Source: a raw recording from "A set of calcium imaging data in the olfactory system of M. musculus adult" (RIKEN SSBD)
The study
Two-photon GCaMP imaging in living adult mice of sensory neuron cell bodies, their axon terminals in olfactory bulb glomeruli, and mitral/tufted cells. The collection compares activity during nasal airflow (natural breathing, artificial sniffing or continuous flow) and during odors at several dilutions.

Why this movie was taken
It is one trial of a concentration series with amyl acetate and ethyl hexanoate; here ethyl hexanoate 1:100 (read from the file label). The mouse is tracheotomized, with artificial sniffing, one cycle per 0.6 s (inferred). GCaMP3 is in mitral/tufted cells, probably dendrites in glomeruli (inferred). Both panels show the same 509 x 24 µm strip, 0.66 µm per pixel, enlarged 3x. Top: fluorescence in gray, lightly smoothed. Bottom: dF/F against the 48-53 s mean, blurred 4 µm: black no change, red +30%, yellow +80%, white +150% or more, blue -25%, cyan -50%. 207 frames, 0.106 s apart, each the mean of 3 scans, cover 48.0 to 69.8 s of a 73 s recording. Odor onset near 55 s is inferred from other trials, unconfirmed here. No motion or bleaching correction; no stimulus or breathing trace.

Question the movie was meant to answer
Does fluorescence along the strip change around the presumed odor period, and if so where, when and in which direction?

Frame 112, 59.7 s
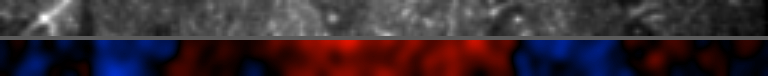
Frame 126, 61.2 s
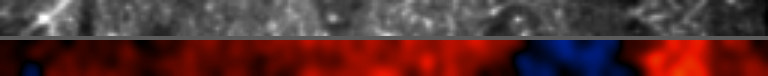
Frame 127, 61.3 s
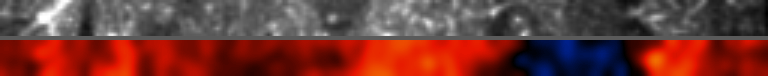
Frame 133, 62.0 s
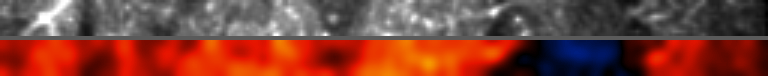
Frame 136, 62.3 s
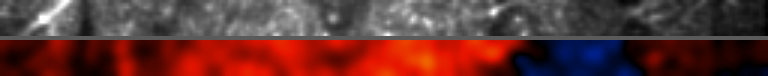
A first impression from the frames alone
The largest mitral/tufted excitation comes at the presumed odor end, not at its onset. Seen: no territory rises strongly near 55 s. From 61.1-61.3 s most of the strip jumps by about 20-35%, and the center reaches about 40-44% by 62.1 s. Per the notes, acetate excitation in this series collapses soon after 61 s, and the weaker ethyl hexanoate trial bursts near 61.3 s. Inference: a multi-glomerular off response to a strong odor. It could come from release of inhibition, from sensory axons recovering from depolarization block or antagonism as concentration falls through an effective range, or from a flow transient when the valve switches. The concentration-sweep idea is attractive because the response lasts several sniffs and shrinks gradually.

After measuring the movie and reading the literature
Smell output surges when the odor likely stops
In both ethyl hexanoate recordings available, from one mouse, most of an imaged strip of the smell center's output cells changed little or dimmed when the odor presumably started, but flared up for a few sniffs about six seconds later, when it presumably ended.

No blank-valve trial, stimulus log or pressure trace exists for these movies, so the cause of what follows is untested, and odor start and end are inferred.

Mitral and tufted cells carry the olfactory bulb's output. In this strip, ethyl hexanoate 1:100 produces its largest excitation at about 61 s, not 55 s. The strip's biggest sniff-to-sniff rise, +0.35, ends at 61.55 s, against 0.055 for the next; 41 of 48 bins peak at 61.1-63 s. The 1:900 movie does the same in 38 of 48 bins. Exceptions are the dark patch, which stays down, and the gap, which rises slowly from about 55.3 s. Motion, focus, clipping and saturation do not explain it, and it appears in both panels and in all three row thirds. Averaging three scans only limits timing to 0.1 s. The excerpt ends at 69.8 s, which hides full recovery but cannot create the burst.

Tufts lead, but 12 of 12 territory peaks lie within 0.14 s of the time set by that territory's own pre-odor sniff rhythm, so this is not a traveling event.

In 3 of 3 acetate movies central excitation begins collapsing at the same moment. Tufts and far end, which acetate had excited strongly, then fall below baseline, while the left stretch still steps up by +0.42 to +0.54, close to the +0.55 and +0.57 with ethyl hexanoate. So part of the event depends on the odor and part is common to 5 of 5 movies.

A later tail at 63-65 s matches the in-odor maps (0.79 with the weaker trial, 0.90 with its own), as lingering odor would. The burst does not (0.37 and 0.00). A concentration sweep therefore suits the tail better than the burst.

My best explanation is rebound or recovery from odor-period suppression, about 45%. A flow transient at the valve follows at about 30%. Measurements against rebound are real: burst, suppression and sniff-amplitude maps are entangled, and at 1:100 the sniff map explains the burst while suppression adds nothing (partial correlation 0.64 against 0.06). At 1:900 the balance leans the other way (0.19 against -0.37). Acetate also suppresses the left dendrite as much, with little overshoot. The rise is mainly in mean level, so I do not claim that sniff responses are amplified.

Off responses are known; the nearest opened paper reports about 2% of responding glomerular regions, and mitral cells show them occasionally. What is left is their extent, in two trials of one mouse and one field. The likely source paper could not be read.

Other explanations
1. Valve or flow transient acting on airflow-sensitive sensory neurons, about 30%. For: burst map follows the pre-odor sniff-amplitude map (0.79 and 0.63; map-shift null 0.01 and 0.042), and the left stretch steps up by a similar amount in 5 of 5 movies whatever the odor. Against: tufts and far end rise in 2 of 2 ethyl hexanoate movies and fall below baseline in 3 of 3 acetate movies; no matching excitation of dendrite or left stretch at the 55 s switch in 5 of 5; the burst outlasts one sniff. A flow step hidden under decaying acetate calcium and post-excitatory suppression is not excluded.
2. Concentration sweep during washout (antagonism or block relieved), about 15% for the burst; better for the tail. For: the 63-65 s tail correlates 0.79 with the 1:900 in-odor map and 0.90 with its own; center at 58-61 s is larger at 1:900 (0.36) than 1:100 (0.15), and the tail lasts longer at 1:100. Against: the burst correlates only 0.37 and 0.00 with those maps; ninefold dilution makes half-rise 0.06-0.19 s later, not earlier, in 6 of 6 territories, but sniffs limit resolution and sniff phase differs between trials. Lower ethyl hexanoate dilutions were not available, so a sweep through them is untested.
3. Acetate residue from the line, under 3%: burst map correlates -0.26 with the acetate on-map and the dark patch stays silent.
4. Odor arriving only near 61 s, about 2%: left suppression and gap rise already start near 55 s.
5. Motion, focus, averaging or display, under 2%.
The remaining few percent are left to causes not considered.

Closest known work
Nearest: PMC3578271 (opened by search words). In vivo mouse calcium imaging of juxtaglomerular cells and glomeruli; OFF responses to isoamyl acetate moved with pulse length; 2% of 91 responding glomerular regions and 3% of responding cells were OFF. Same: excitation at odor end in the glomerular layer. Left as new: most of one strip (41 and 38 of 48 bins) in presumed M/T neuropil, in two trials of one mouse.
PMC4219419 (opened): mitral cells occasionally show off responses; none in almost 1000 early tufted cell-odor pairs. Same: off responses known; differs: single cells.
PMC6397952 (opened): a subset of M/T cells prefers concentration decrements. Differs: spikes, not field-wide.
PMC3610170 (opened): sniff bursts at odor offset give apparent M/T responses; artificial sniffing should limit this, but not a flow step.
PMC6597857 (opened): small transients after odor attributed to incomplete clearance; bears on the tail.
PMC11908152 (opened): non-monotonic M/T dose responses; no offset result in the passages read.
PMC8059884 (opened): M/T suppression usually mirrored in glutamate input, so release could be presynaptic.
PMC13116878 (opened): airflow drive differs between glomeruli.

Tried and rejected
Spread from far tufts to center: 12 of 12 peaks match pre-odor sniff phase. My own earlier wording that clean-air sniffs are enhanced: withdrawn, because the rise is mainly in the mean. Suppression depth as sole cause: fails in 3 of 3 acetate movies for the dendrite and in the partial correlation at 1:100. Pure sweep for the burst: poor map match, though good for the tail. Acetate contamination: wrong map. Motion, focus, clipping, display: checks. Loss of nasal flow during odor: unlikely, as sniff modulation persists, e.g. dendrite at 1:900 0.115 in 58-61 s against 0.122 before; but at 1:100 it is reduced (0.065 against 0.125), so a partial flow drop is not excluded. PMC5719977: no match for offset words.

